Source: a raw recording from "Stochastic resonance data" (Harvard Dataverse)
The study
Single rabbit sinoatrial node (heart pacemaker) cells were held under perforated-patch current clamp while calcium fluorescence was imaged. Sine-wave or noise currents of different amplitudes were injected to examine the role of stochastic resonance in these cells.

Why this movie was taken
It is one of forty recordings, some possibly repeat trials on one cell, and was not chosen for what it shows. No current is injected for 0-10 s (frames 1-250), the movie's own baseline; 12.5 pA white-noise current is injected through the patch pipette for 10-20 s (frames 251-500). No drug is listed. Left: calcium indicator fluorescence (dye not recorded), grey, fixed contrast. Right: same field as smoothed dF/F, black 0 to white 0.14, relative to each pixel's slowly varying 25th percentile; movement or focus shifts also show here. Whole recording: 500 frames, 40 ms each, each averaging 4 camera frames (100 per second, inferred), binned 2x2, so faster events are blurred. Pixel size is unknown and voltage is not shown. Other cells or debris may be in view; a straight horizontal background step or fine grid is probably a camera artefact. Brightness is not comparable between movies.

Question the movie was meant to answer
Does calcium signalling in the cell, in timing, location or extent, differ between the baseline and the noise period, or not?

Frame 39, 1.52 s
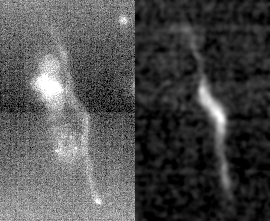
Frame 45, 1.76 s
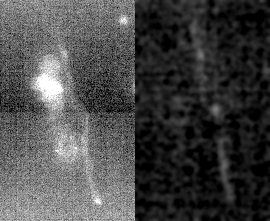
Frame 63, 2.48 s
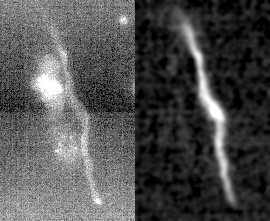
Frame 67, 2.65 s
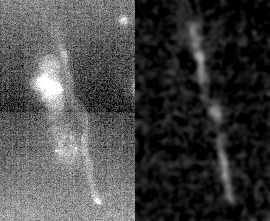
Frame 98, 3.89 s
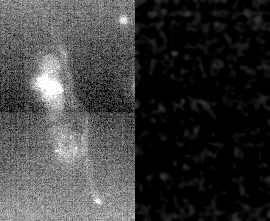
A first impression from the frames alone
The first release after a beat seems to fail if it comes early and succeed if it comes late. Seen (onset times from the notes): the first mid-cell release after a beat began about 0.92, 0.84 and 0.80 s after the previous beat's opening release when it became a beat (2.36, 4.93, 5.73 s). It began about 0.69, 0.64, 0.72 and 0.60 s after when it stayed local (3.05, 6.37, 9.58, 14.59 s). The two groups do not overlap, and the failed releases were about as strong mid-cell as the successful ones. Established: after a beat, L-type channels, ryanodine receptors and store content recover over hundreds of milliseconds. Inference: a strong release in a cell not yet recovered cannot recruit the arms, so the race between the local calcium cycle and recovery of excitability would set the outcome. The interval straddling the start of noise would then have begun with an early release at 9.58 s, before any current. The split was found after the fact in seven events. It does not explain later failures, such as 7.25 s, which came well after a beat.

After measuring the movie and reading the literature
Early calcium releases after a beat often fail
In one rabbit heart pacemaker cell, apparently filmed twice, the five local calcium releases that died out before any current was injected were among the earliest and weakest to follow a beat, while the eleven that were followed by a full beat came mostly later and started more strongly, so timing and strength cannot be fully separated.

This pacemaker cell repeatedly starts calcium release at its mid-cell bend. Sometimes both arms then light up almost together, as expected for an action potential; sometimes the release creeps a short way and dies. The first reader proposed that the first release after a beat fails if early and succeeds if late.

What the claim most needs, voltage and more cells, was not available. The one different cell that could be scored (605) does not support it. Everything below concerns one cell, apparently filmed twice.

In recording 593, three first releases became beats (0.79-0.95 s after the previous beat's opening release) and four stayed local (0.61-0.74 s). The gap is 1.4 frames. Timed from the cell-wide upstroke it disappears at four of six thresholds, and a weak release at 19.4 s that the reader missed breaks the split at the two lowest. In 599, eight baseline first releases became beats at 0.72-0.86 s and two failed at 0.51 and 0.65 s, at every threshold. The order repeats; the cut-off does not.

Could averaging have made it? Each frame averages four camera frames, so onsets carry about half a frame of error. Simulated jitter keeps the onset-to-onset separation in 99.5% of trials for the baseline and noise events of 593 and 99.99% for 599, but the upstroke-based one in only 37% and 76%. The smoothed dF/F could hide weak releases, and did at 19.4 s. The movie is a whole recording, so excerpting did not produce it, though the file end censors the last release.

The claim that failed releases were about as strong is not upheld in general. At 40 ms, baseline first releases that became beats were slightly stronger in both recordings. Matched pairs suggest that both matter: at similar strength the later release became the beat in 12 of 12 pairs, and at similar delay the stronger did in 12 of 12; these pairs share events. A membrane clock merely capturing late releases is disfavoured, since no beat arrives on schedule after six of seven failures, but one failure under noise was followed by a beat within about 0.25 s.

The order is seen; refractoriness, store recovery and cause are untested. The source paper, in the passages read, does not report this. The nearest known result is the failed ignition under adenosine (PMC9730041); rabbit work already ties release timing to the next beat and finds later releases larger (PMC3695077). What is left is a small, partly replicated case: outcome ordered by delay and strength in one undrugged cell.

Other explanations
1. Release strength alone, timing being a proxy. About 20%. For: 40 ms strength separates baseline first releases in both recordings; stronger wins in 12 of 12 delay-matched pairs; noise-period failures are mostly weak. Against: later wins in 12 of 12 strength-matched pairs, which share events; a weak late release (599 frame 142, 0.026) became a beat while stronger early ones failed (0.045, 0.046).
2. Capture by an independent membrane clock, any release just before a beat being scored a success. About 12%. For: arm upstroke lags onset by about 0.06-0.18 s at baseline; this bias is present in 605; in 599 under noise the early failure at frame 396 is followed by a beat about 0.25 s later. Against: after the other 6 counted failed first releases the next beat opens 0.9-4.4 s later (2 baseline-only at 1.0 and 2.4 s in 593, 1 at 0.9 s in 599; the other 3 extend into or lie in noise), not on schedule. A state change that both hastens release and removes drive would give the same picture.
3. Chance from a post hoc split. About 8%. For: few events, reference and threshold dependence, one cell. Against: same ordering in 599, which the first reader did not use.
4. Movement, focus, averaging or display artefact. Below 1% for the events; see the report for averaging and timing.

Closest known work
PMC9730041 (opened in passages) is the nearest: under adenosine, LCR ensemble growth was insufficient and failed to generate an AP, a 'failed AP attempt' (Figure 7D). Same: release without a beat, from insufficient growth. Differs: drug-induced and not sorted by delay. Left as new: within one undrugged cell, outcome ordered by delay after the beat as well as by early strength.
PMC3695077 (opened in passages): rabbit SAN cells; LCR timing predicts the next AP and later LCRs are larger and longer. Differs: beats that occur, and earlier coordinated LCRs go with shorter cycles.
PMC8063038 (opened in passages): failed ignitions while dormant guinea-pig cells wake (Figure 4C). Differs: no delay rule in the passages read.
PMC13174630 (opened in passages): source; noise and subthreshold signals.
PMC4337365 (opened in passages): review; nothing on early releases found.
PMC3923067 (not opened, abstract opening only): cycle-length restitution in a model cell.

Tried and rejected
- Motion or repeated-frame artefact.
- One fixed cut-off for the cell: two 599 beats precede a 593 failure.
- Time since last beat as a rule for all releases: fails at 7.25 s and later.
- Strength alone or time alone: matched pairs favour both, 12 of 12 each way.
- Extension to 605: overlap, biased definition.
- Six thresholds, 0.02-0.06: onset-to-onset split in 593 fails at two once the missed release is included; upstroke split overlaps at four.
- 19.88 s prediction: untestable, the file ends.

